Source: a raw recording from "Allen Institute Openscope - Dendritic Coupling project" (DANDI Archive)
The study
The project asks whether coupling between apical dendrites and cell bodies of visual cortex pyramidal neurons depends on how well visual input matches predictions. Mice were habituated to Gabor-patch sequences and natural movies, whose patterns were violated in later sessions.

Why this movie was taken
It is one of many sessions, not chosen for what it shows, and may be uneventful. Awake head-fixed male mouse 635489 (Cux2-CreERT2;Camk2a-tTA;Ai93, 162 days old), free to run on a wheel; anteromedial visual area. Layer 2/3 pyramidal neurons express GCaMP6f (brighter when calcium rises). Two planes imaged together by two-photon mesoscope: left, nominal 64 µm, aimed at apical dendrites (may include upper somata); right, 183 µm, aimed at cell bodies. Bright cells can ghost at the same spot in the other panel. Contrast is fixed, set separately per panel. Excerpt of 50.18 s, 160 frames; 9.5 Hz, 3 raw frames averaged per frame, motion-corrected and denoised by the authors; scale not recorded. Movies: 'flower' forward 0.7-9.7 s, 'worms' forward 10.7-19.7, 'Touch of Evil' forward 20.7-29.7, 'flower' reversed 30.7-39.7, 'flower' forward then reversed 40.7-49.8; 1 s blanks between. Running (2.5 s means): 2-4 cm/s at 17.5-25 s, 2 cm/s at 45-47.5 s, otherwise 0.

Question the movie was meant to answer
How does calcium activity in each plane vary over time, and does it relate to the movies, their playback direction or running?

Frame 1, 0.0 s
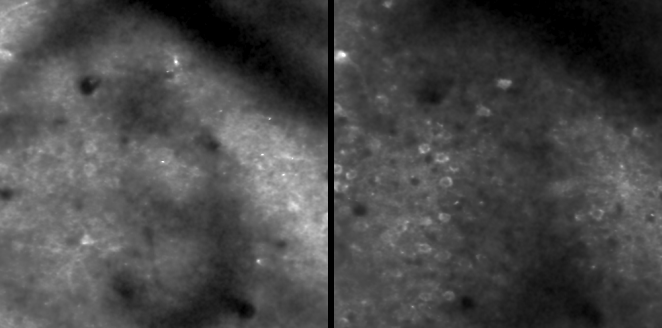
These layer 2/3 pyramidal neurons of the anteromedial visual area gather visual input mostly on basal and proximal dendrites, while their apical tufts near the pia receive much of the feedback from higher areas, which may carry predictions. Spikes open voltage-gated calcium channels in the soma and can travel back into the apical dendrite; strong tuft input can also trigger local dendritic calcium events. GCaMP6f reports either as a brightening that rises in tens to hundreds of milliseconds and fades over roughly a second or less. Forward and reversed movies will test whether soma and dendrite calcium follow content, playback order or running.

Now the mouse is still and the first movie has not begun. In the deeper plane, many somata are dim rings because the sensor stays out of the nucleus, as in healthy cells; two toward the shadowed edge look more filled, perhaps from heavy expression or nuclear sensor. The shallow plane is mostly diffuse neuropil with bright points, probably dendrites in cross-section, and blood vessels appear as dark gaps and shadows. The brightest cell, at the deeper plane's edge, has a match in the shallow plane, so one may be a ghost. One frame cannot separate activity from resting brightness.

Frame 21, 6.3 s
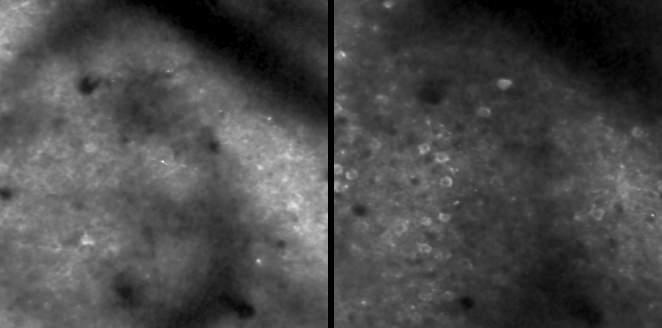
Activity in these neurons stays sparse and brief as the flower movie starts with the mouse still, which is typical of layer 2/3, where few cells spike strongly at once. At 0.9 s, about 0.2 s after movie onset, an isolated soma low in the deeper plane and another at its corner brighten, then are dim again by 2.2 s. The two filled somata near the shadow also fire: one flares at 1.9 s and is back at rest by 2.5 s, the other flares at 4.7 s and has mostly recovered by 5.4 s. Heavy expression or nuclear sensor may explain their resting fill, but not these transients. They look like short spike bursts, though one presentation cannot tie them to the movie.

The brightest edge cell was active at the start, since it fades over several seconds. Its shallow match fades too, which fits a ghost but does not exclude shared soma-dendrite calcium. In the shallow plane, one dendrite-like point is brightest at 0.6-1.3 s and declines over about 4 s while a neighbouring point stays steady, so its calcium probably fell through waning repeated activity rather than one transient.

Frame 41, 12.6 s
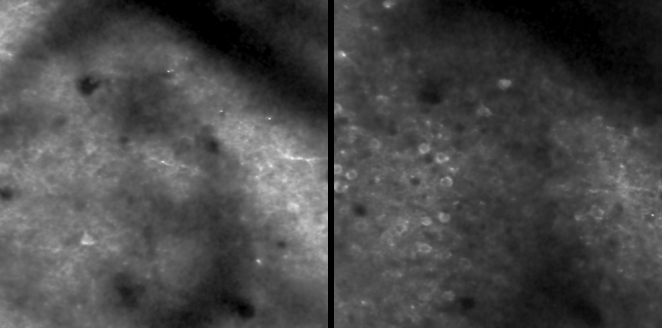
Two kinds of calcium signal with different time courses overlap here. Around 9.5 s, just before the flower movie ends, a ring-shaped cell in the shallow plane and a dendrite-like point elsewhere in it brighten, and both are largely back down by 10.4 s. That speed fits brief calcium transients, and the ring's dark nucleus suggests an upper layer 2 soma. Both begin before the blank, so they are not offset responses. A second deeper-plane edge cell, the one nearest the shadow, does rise as the movie ends: it is still dim at 9.5 s, peaks at 10.1 s in the blank and is nearly back by 10.7 s. An offset response is possible there, but one event cannot show it.

By contrast, a horizontal dendrite in the bright shallow neuropil beside the vessel shadow brightens gradually from about 8 s, peaks near 12.3 s and is still visible in "worms", while another thin process appears in the deeper plane. Over the same period one filled soma narrows to a triangular profile with almost no loss of brightness. The quiet tissue around them shows no matching field-wide change, so slow local calcium in these processes is likelier than the whole plane shifting in depth, though a small shift cannot be excluded. The mouse is still, so running does not explain either.

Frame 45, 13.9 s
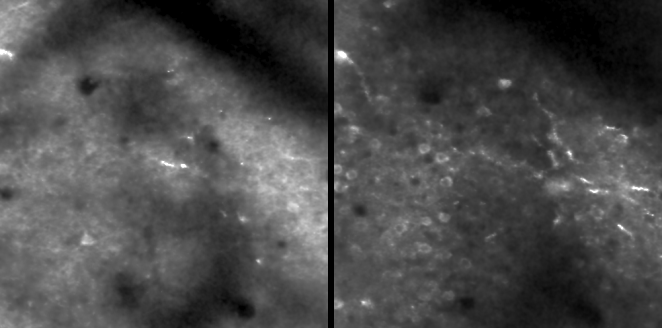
A large part of a dendritic arbor now fills with calcium almost at once, probably because one layer 2/3 neuron fired a strong burst. Several deeper-plane processes are slightly brighter at 13.6 s and bright along much of their visible length by 13.9 s. They spread out around a blurred glow that may be an out-of-focus soma or trunk. Such a joint rise fits spikes spreading back into the dendrites better than one local event, although a broad dendritic spike or neighbouring cells firing together remain possible. A depth jump is unlikely, since nearby somata largely keep their outlines.

Shallow dendrite segments brighten in the same frame and could be this cell's apical branches, but no connection is visible. The edge cell also reactivates, outlining an attached process, while other somata flash separately.

The earlier horizontal shallow dendrite has faded, making calcium a more plausible contributor than one-way drift alone. "Worms" is playing and the mouse is still, so running does not explain the burst.

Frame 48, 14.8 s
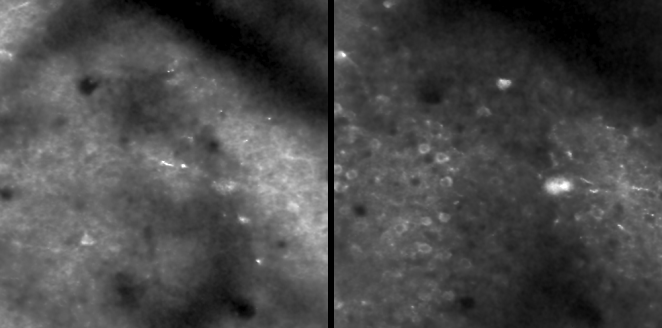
The neuron at the centre of this arbor probably did fire a strong burst, because its soma now carries a large calcium load while its dendrites are already clearing theirs. In the deeper plane, the processes peak around 14.2 s and are mostly faded by 14.8 s, whereas the former blurred glow brightens until about 14.5 s and stays bright. Thin dendrites have much membrane for their volume, so calcium rises and is cleared quickly there; the larger soma, perhaps including its nucleus, changes more slowly. In layer 5 neurons of primary visual cortex, calcium events likewise rise and decay more slowly in the soma than in the dendrites (PMC6974354). The dendritic lead therefore does not show that the event began in the dendrites.

One cell may not explain everything: the soma looks two-lobed, and some processes converge on a separate faint spot beside it. A soft patch at the matching shallow position follows the soma and is probably a ghost. The brightest shallow segment does lie above a faint deep process, but its calcium change is nearly three times larger, so it is no ghost of that process. It rises, peaks and declines with the deeper dendrites, as expected of this cell's own apical branches. "Worms" continues and the mouse remains still.

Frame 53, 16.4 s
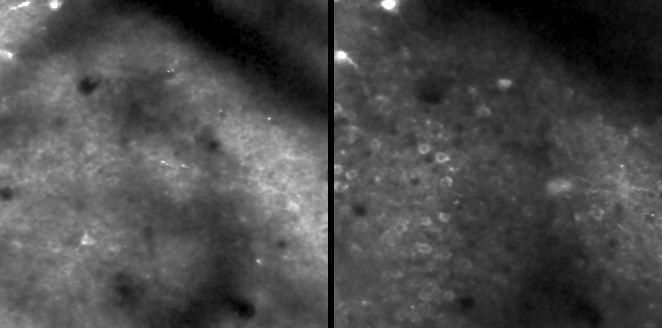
The neuron that burst is now clearing its calcium while a separate group of cells becomes active. Its soma fades steadily from 14.8 s and keeps only a modest glow by 16.4 s, whereas its brightest dendritic stretches are largely dim by 15.5 s, supporting slower clearance in the soma. The bright shallow dendrite segments also dim without a second rise, so the burst was not repeated. The fine processes around the faint neighbouring spot persist at a lower level, possibly a second cell or a branch point.

By 16.4 s, two deeper-plane edge cells brighten sharply, nearly together, one lighting its attached process. Their shallow matches may be ghosts, but a nearby shallow streak brightening from 16.1 s has no obvious deep match and may be a real dendrite. Shared input or coincidence could explain this pairing. "Worms" is still playing and running is not yet recorded.

A filled soma near the shadow fires again: it climbs from 13.6 s, peaks at 15.2 s and drops sharply by 15.5 s. Its peak comes after the arbor's, so the two cells overlap in activity without sharing one time course.

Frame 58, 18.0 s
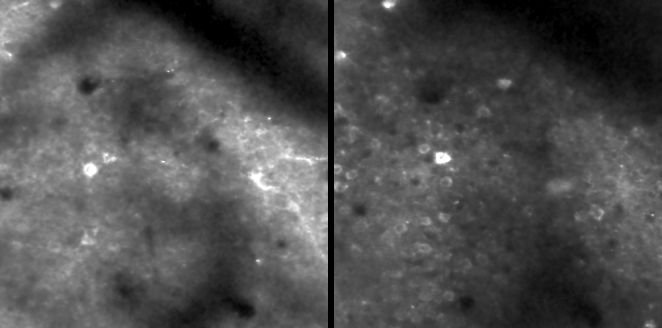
Several cells and dendrites in both planes now load with calcium almost together, as running begins in this 2.5 s bin. In the shallow plane a soma appears as a ring at 17.7 s and is bright and filled by 18.0 s, with no comparable flash beneath it, so this is probably a real upper layer 2 neuron. A deeper soma fires between those frames; the smaller patch beside the shallow neuron lies at its matching position and is probably its ghost.

Shallow dendrite branches near the vessel shadow rise more gradually, clear at 17.7 s and strong at 18.0 s. The deeper arbor below them keeps fading, so they show no sign of repeating its earlier burst. They may belong to a neuron whose soma is outside both planes, or carry a local dendritic calcium event.

The deeper edge cells fade from about 17.0 s. Running-related arousal could contribute to the new activity, but "worms" is still playing and most somata stay quiet, so coincidence remains possible.

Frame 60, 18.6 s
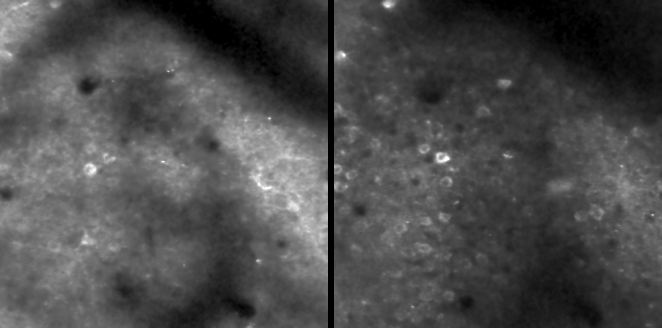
These neurons are now clearing a shared, brief calcium load rather than staying active as running continues. The shallow soma and its deeper counterpart stay bright through 18.3 s, with the deeper one slightly larger, then both dim to rings by 18.6 s. The returning dark nuclei suggest intact cells whose filled look came mainly from very bright cytoplasm saturating the display. The patch beside the shallow soma rises and falls with the deeper cell, strengthening the ghost reading.

The shallow branches near the vessel shadow hold their calcium until 18.3 s, when finer processes farther up are also clearest, then fade sharply. The wide extent of this rise and fall makes one small local event less likely, but it may involve several neurons.

A short deeper process brightens by 18.6 s as the others decline, so activity is not fully synchronous. "Worms" still plays and running is still recorded, so neither alone sustains these responses; a link to running onset remains possible.

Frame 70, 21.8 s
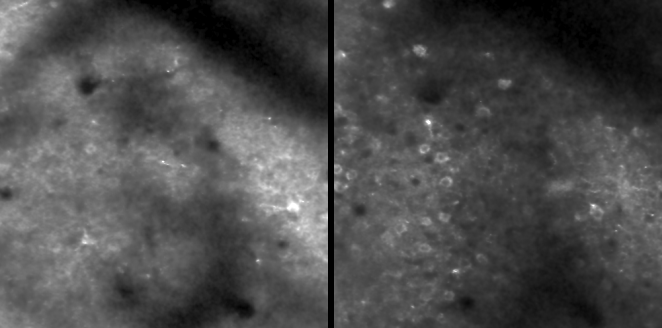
Activity passes between small, changing sets of neurons as "worms" ends, rather than settling into a sustained running state. In the deeper plane, a soma that was a faint ring starts to brighten at 19.3 s, peaks near 19.6 s and is almost at baseline by 20.8 s. It is the isolated soma that fired weakly at 0.9 s in the flower movie, so one content is not required. The rise begins before the blank, so the movie ending did not trigger it.

The shallow branches near the vessel shadow reload by 19.6 s together with a bright spot where processes converge. They fade through the blank, then the spot and adjoining processes brighten again by 21.8 s. No similarly bright deep structure matches the spot, so this is probably real repeated activity, perhaps at an apical branch point or in a small upper soma.

A deeper soma close to the radiating arbor flares at 20.5 s, still in the blank, so the onset of "Touch of Evil" at 20.7 s did not trigger it. It dims, then partly returns at 21.8-22.1 s, when a separate soma and two compact spots are also lit. Visual drive is possible for those later events, but continued running and a single presentation leave the cause open.

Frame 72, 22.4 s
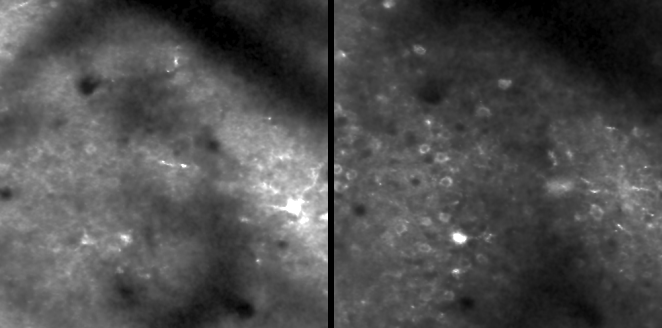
An upper neuron, or a thick apical branch point, now takes on a large calcium load through much of its visible arbor, as expected from a burst or broad dendritic spike. The shallow spot where processes converge jumps to a broad, soma-like body by 22.1 s, and by 22.4 s several branches radiate brightly from it. This favours a small upper soma over a local dendritic event.

The deeper processes of the radiating arbor and the blurred glow beside it follow at 22.4 s. They could include the upper cell's basal dendrites, but 0.3 s sampling and no visible connection leave separate neurons possible. The shallow segments that lit with that arbor at 13.9 s begin to brighten in the same frame, favouring a repeat by the same deeper neuron.

A deeper soma also begins to brighten at 22.1 s and saturates by 22.4 s; the patch at its shallow match is probably a ghost. The flickering soma near the arbor and one compact spot fade. "Touch of Evil" is about 1.5 s in and running continues, so content and arousal remain entangled.

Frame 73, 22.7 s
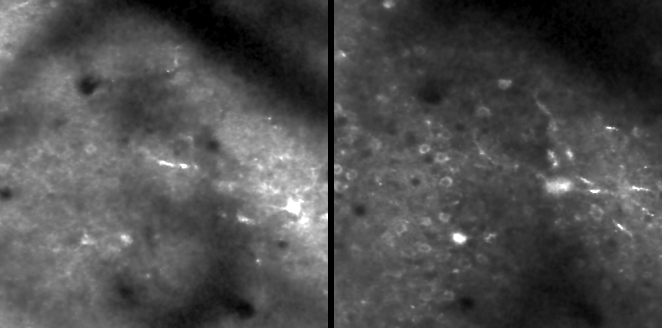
The neuron at the centre of the radiating deeper arbor probably fires another strong burst. Its blurred soma goes from a faint glow at 22.4 s to a bright body at 22.7 s, while nearby dendrites brighten and two long, thin processes appear, one of them reaching away from the soma. This joint rise again fits spikes spreading back through the dendrites, although soma and dendrite onsets cannot be ordered at this sampling. The first burst came during "worms" with the mouse still; this one comes 2 s into "Touch of Evil" during running, so neither one movie nor running is required.

The upper cell's branches dim while its body stays bright, consistent with faster dendritic clearance. Its decline as the deeper soma rises makes separate neurons more likely, though processes beneath it could still be its basal dendrites.

The same shallow segments that accompanied the first burst brighten again in step with the deeper dendrites. The brightest overlies a fainter deep process, but its change is far larger than that process could leak into it. Two matching joint events make these segments probable apical branches of the deeper neuron, although no connection is visible.

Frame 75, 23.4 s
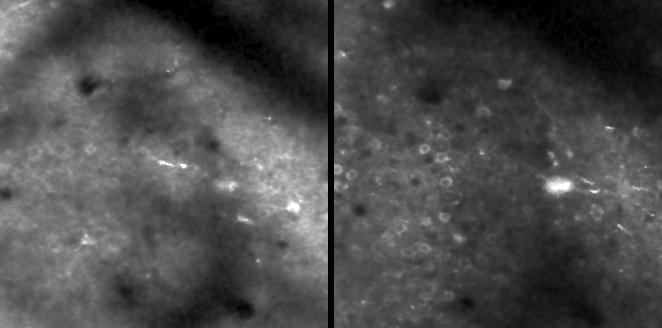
The neuron at the radiating arbor repeats the sequence of its first burst: its soma keeps loading with calcium while its dendrites clear theirs. The soma grows brighter and broader from 22.7 to 23.4 s. The long process reaching away from it toward the vessel shadow is clearest at 23.0 s and mostly faded by 23.4 s, along with the thin curved one on the other side; the short segments nearby dim too. Seeing this order twice suggests a stable difference in calcium handling between compartments, helped by their size, though slow filling of the nucleus or continued spiking could prolong the somatic rise. A shallow patch growing at the soma's matching position is probably its ghost.

The shallow segments follow the dendrites rather than the soma. They began rising in the same frame as the deeper processes, at 22.4 s, and at 23.4 s they keep a little over half of their peak, against about 40% in the deeper ones. That small lag supports one neuron with its apical branches in the upper plane. The upper cell and the other saturated deeper soma are recovering, the latter together with a small process beside it, probably its dendrite. "Touch of Evil" and running continue throughout, so neither explains these opposite trends.

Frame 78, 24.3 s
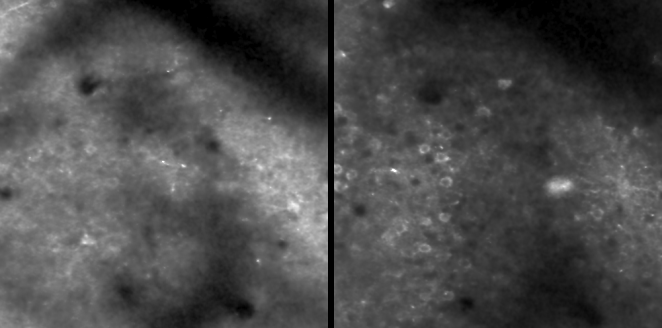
The neuron at the radiating arbor has stopped bursting strongly and is clearing its calcium, again more slowly in the soma than in the dendrites. Its remaining bright dendritic segments drop sharply by 23.7 s and are faint traces by 24.0 s, while the soma dims gradually and still glows at 24.3 s. From their peaks, dendrites lose half their rise in about 0.6 s and the soma in about 1.1 s. It shows no dark nucleus as it dims, unlike the earlier cells that returned to rings, so it probably lies partly out of focus or has calcium signal in its nucleus. The matching shallow patch fades with it, as expected of a ghost.

The arbor-linked shallow segments fall just as quickly as the deeper dendrites, leaving two weak points, and the upper cell keeps recovering. Fine processes around the separate faint spot remain visible after their brighter neighbours fade, so part of their signal is probably resting fluorescence.

One compact deeper process among the ring-shaped somata brightens at 24.0 s and remains bright at 24.3 s, without a clear somatic partner. "Touch of Evil" and running both continue, so neither is enough to keep the bursting neuron active.

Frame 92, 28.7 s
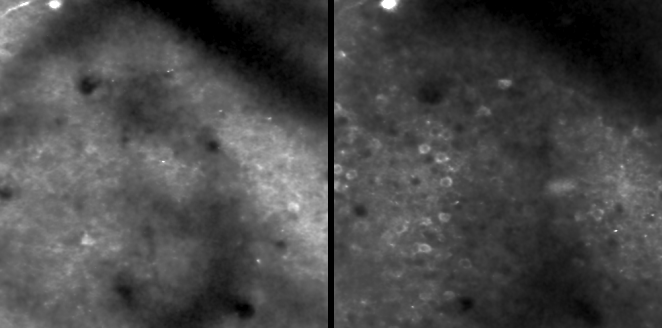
The network returns to sparse, brief firing as the mouse stops running, with no general collapse or surge. A deeper soma flares at 24.6 s, at the end of the running bin, its faint shallow match probably a ghost, and is dim again by 25.9 s. A ring-shaped neighbour brightens at 27.2 s, fills at 27.5 s and is near baseline by 28.7 s, its dark nucleus visible again as it fades.

The edge cell nearest the shadow, which fired at 16.4 s, loads strongly from 26.5 s and remains saturated. A shallow process beside it, with only a fainter deep counterpart, brightens at the same time but has thinned by 28.1 s. This looks like soma and apical dendrite sharing a burst, the dendrite clearing first, though no connection is proven. The cell's burst at 16.4 s also came without recorded running, so movement is not needed.

The radiating arbor's soma does not simply fade: it brightens slightly again at 26.8-27.2 s, by about a tenth of its burst, while its dendrites stay flat. Weak renewed spiking, or a second cell in the same blur, could explain this and prolong its slow decline. A compact spot near it lights by 28.1 s. "Touch of Evil" plays throughout.

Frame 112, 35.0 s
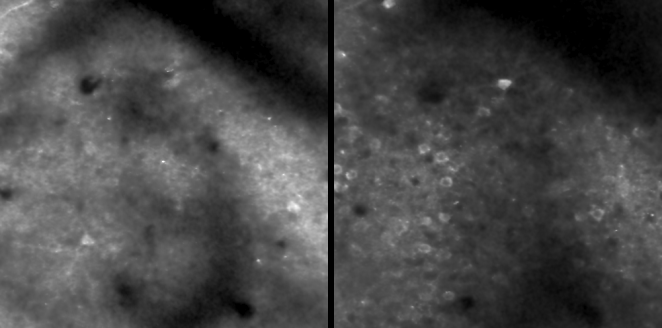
The reversed flower movie begins with brief firing in a few separate cells, not a shared response, while the mouse stays still. At 30.9 s, about 0.2 s after onset, a small cluster near the deeper plane's corner flashes. At 31.9 s a ring-shaped soma beside the radiating arbor peaks, its nucleus still dark, and so does the upper neuron that burst at 22.4 s. The two do not align, so neither is the other's ghost. The upper neuron's rise is weaker this time, about half its displayed burst, and its branches stay dark, so running is not needed for it to fire.

The filled soma near the shadow then loads strongly. It is saturated by 32.5 s with a short process attached, and remains above its earlier level at 35.0 s. A shallow patch at its matching position rises and fades with it. That patch barely moved when this soma fired more weakly at 4.7 and 15.2 s, so it may combine a ghost with a real shallow process of this cell. A shallow streak and a separate point also brighten a little at 32.5 s.

The radiating arbor's soma and the edge cell keep clearing, the first now barely visible, so nothing in the reversed movie has re-engaged them. One presentation cannot separate playback direction from spontaneous activity.

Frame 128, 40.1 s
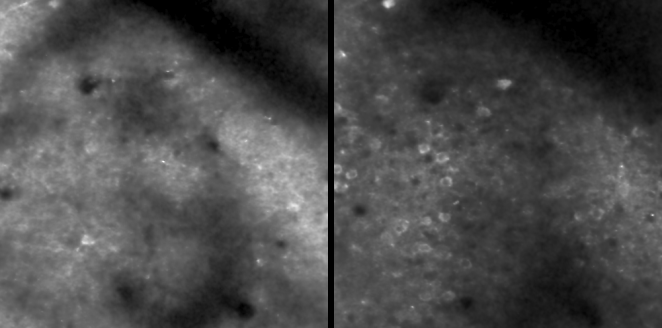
The filled soma near the shadow fires its strongest burst yet, about 6 s into the reversed flower movie. It is near its previous level at 36.0 s, then saturated from 36.3 s with several dendrites radiating from it. A beaded line also lights up toward the ring-shaped somata, perhaps a thin dendrite or axon of this cell, although gaps leave the connection unproven. By 37.6 s these processes have faded while the soma stays saturated. It falls below its 35.0 s brightness by 40.1 s, so it was still clearing earlier calcium then.

The edge cell nearest the shadow and a shallow process beside it are already brighter at 36.0 s and peak at 36.3-36.6 s too, so shared input is possible. The filled soma's shallow match may be part ghost. A separate shallow streak and point have no deep match and are probably real dendrites. Both follow this soma, flashing faintly with its 32.5 s event and strongly at 36.6 s, then dimming by 37.3 s, so they are candidate apical branches of it.

The upper neuron rises slightly at 36.3 s, again with the mouse still. Most other cells stay quiet, and no shared offset response appears 0.4 s into the blank.

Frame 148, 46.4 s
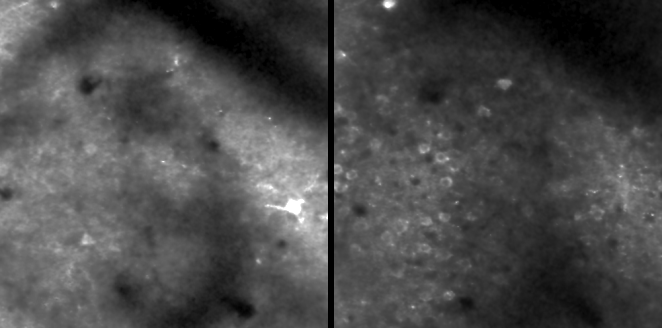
The upper neuron of the shallow plane fires what looks like a strong burst, loading soma and branches with calcium together. Its triangular soma and one process are faint through 45.4 s and rise at 45.8 s; by 46.1-46.4 s the soma saturates and several branches light up, favouring spikes spreading into the dendrites over a local event. No bright soma lies beneath it, so this is no ghost. It is the cell that burst at 22.4 s. Both of its branch-filling bursts fall in running bins, whereas its weaker rises at 31.9 and 36.3 s came with the mouse still. Arousal may therefore strengthen its bursts without being needed for firing. In this area running on average lowers activity during visual stimulation, although many individual cells increase (PMC8967903). The burst also comes shortly after the movie's likely midpoint switch to reversed playback, so the two are confounded.

Activity elsewhere remains staggered. A deeper soma flashes at 44.2 s and is dim by 45.4 s, when the edge cell nearest the shadow flares strongly; deeper cells near the arbor brighten briefly at 45.1 s. Shallow processes close to the vessel shadow brighten at 45.4 s and persist. Most somata stay quiet, so neither running nor reversal recruits the population broadly.

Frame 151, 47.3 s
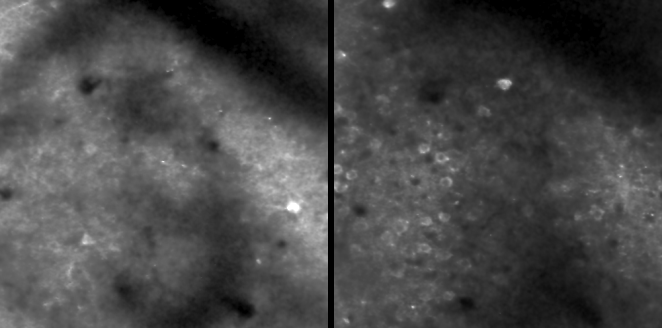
The upper neuron is now clearing calcium from its dendrites inward, with no sign of a second burst. Its outlying branches are strongest at 46.4 s and mostly lost in the neuropil by 47.0 s. The process attached to the soma fades more slowly, leaving a weak stub at 47.3 s, and the soma stays saturated. The soma's change from angular to rounder and smaller is probably its dendrite bases dimming, not a change in cell shape. This gradient fits faster clearance in thin processes, although display saturation hides how far somatic calcium has fallen. The shallow processes near the vessel shadow fade alongside it.

In the deeper plane, a short process by the radiating arbor flashes at 46.7 s and is gone by 47.0 s, without its soma reloading. The filled soma near the shadow starts a new rise at 47.3 s, showing no bright dendrites yet. Running and probably reversed playback continue through these opposite trends, so neither alone sets each cell's timing.

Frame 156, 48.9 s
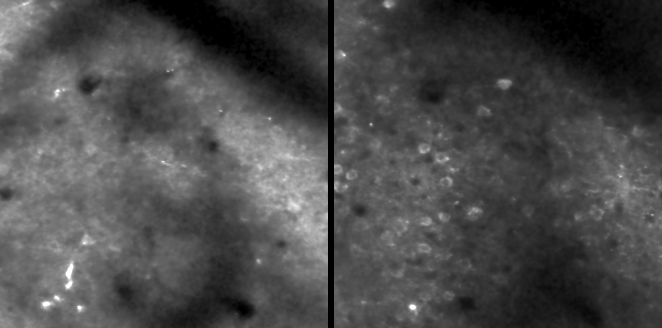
A new set of dendrites takes over and holds its calcium as the upper neuron shuts down. In the shallow plane, a faint process brightens at 47.7 s, and by 48.0 s it and several nearby segments saturate, staying so through 48.9 s. A compact spot below rises in step, matching one weaker shallow point. It could be an apical trunk in cross-section feeding these tuft branches, with that point as its ghost or continuation; the other segments have no deep match, so are probably real dendrites. A hold of about 1 s, longer than earlier dendritic peaks, suggests sustained bursting or a dendritic plateau, though saturation may mask decay. It begins as recorded running ends and outlasts it.

The upper soma is faint by 48.0 s. The filled soma near the shadow peaks at 47.7 s and recovers without lighting its dendrites, suggesting a weaker burst. A cell by the radiating arbor flashes at 48.3 s, a deeper ring-like soma brightens at 48.9 s, and separate shallow processes near a dark vessel gap rise gradually.

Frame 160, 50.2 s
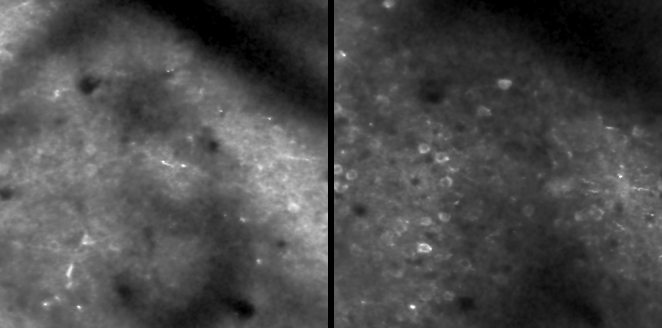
The tuft-like dendrites are now clearing their calcium with no second rise. Their shallow segments narrow and dim steadily from 49.2 s, and only the thickest is still clear at 50.2 s. The deeper compact spot fades in step, supporting a common neuron. This smooth decline from saturation means that the earlier hold may have been partly a display limit, rather than a true plateau.

Meanwhile, the radiating arbor begins to re-engage: by 50.2 s several deeper processes brighten, including one near the vessel shadow, while the soma's glow is only slightly raised. The soma has reached about a tenth of its earlier burst and the dendrites about a fifth, the same dendritic lead seen in the first frames of both bursts, so this may be a new burst just starting. The shallow segments that joined both earlier bursts brighten in step, for the third time, strengthening the case that they are this cell's apical branches, though no connection is visible.

A deeper ring-shaped soma, the one that fired at 27.5 s, is brightest in this last frame but was already rising at 49.9 s. The movie ended at 49.8 s, so an offset response is possible, but one trial cannot separate it from spontaneous firing.

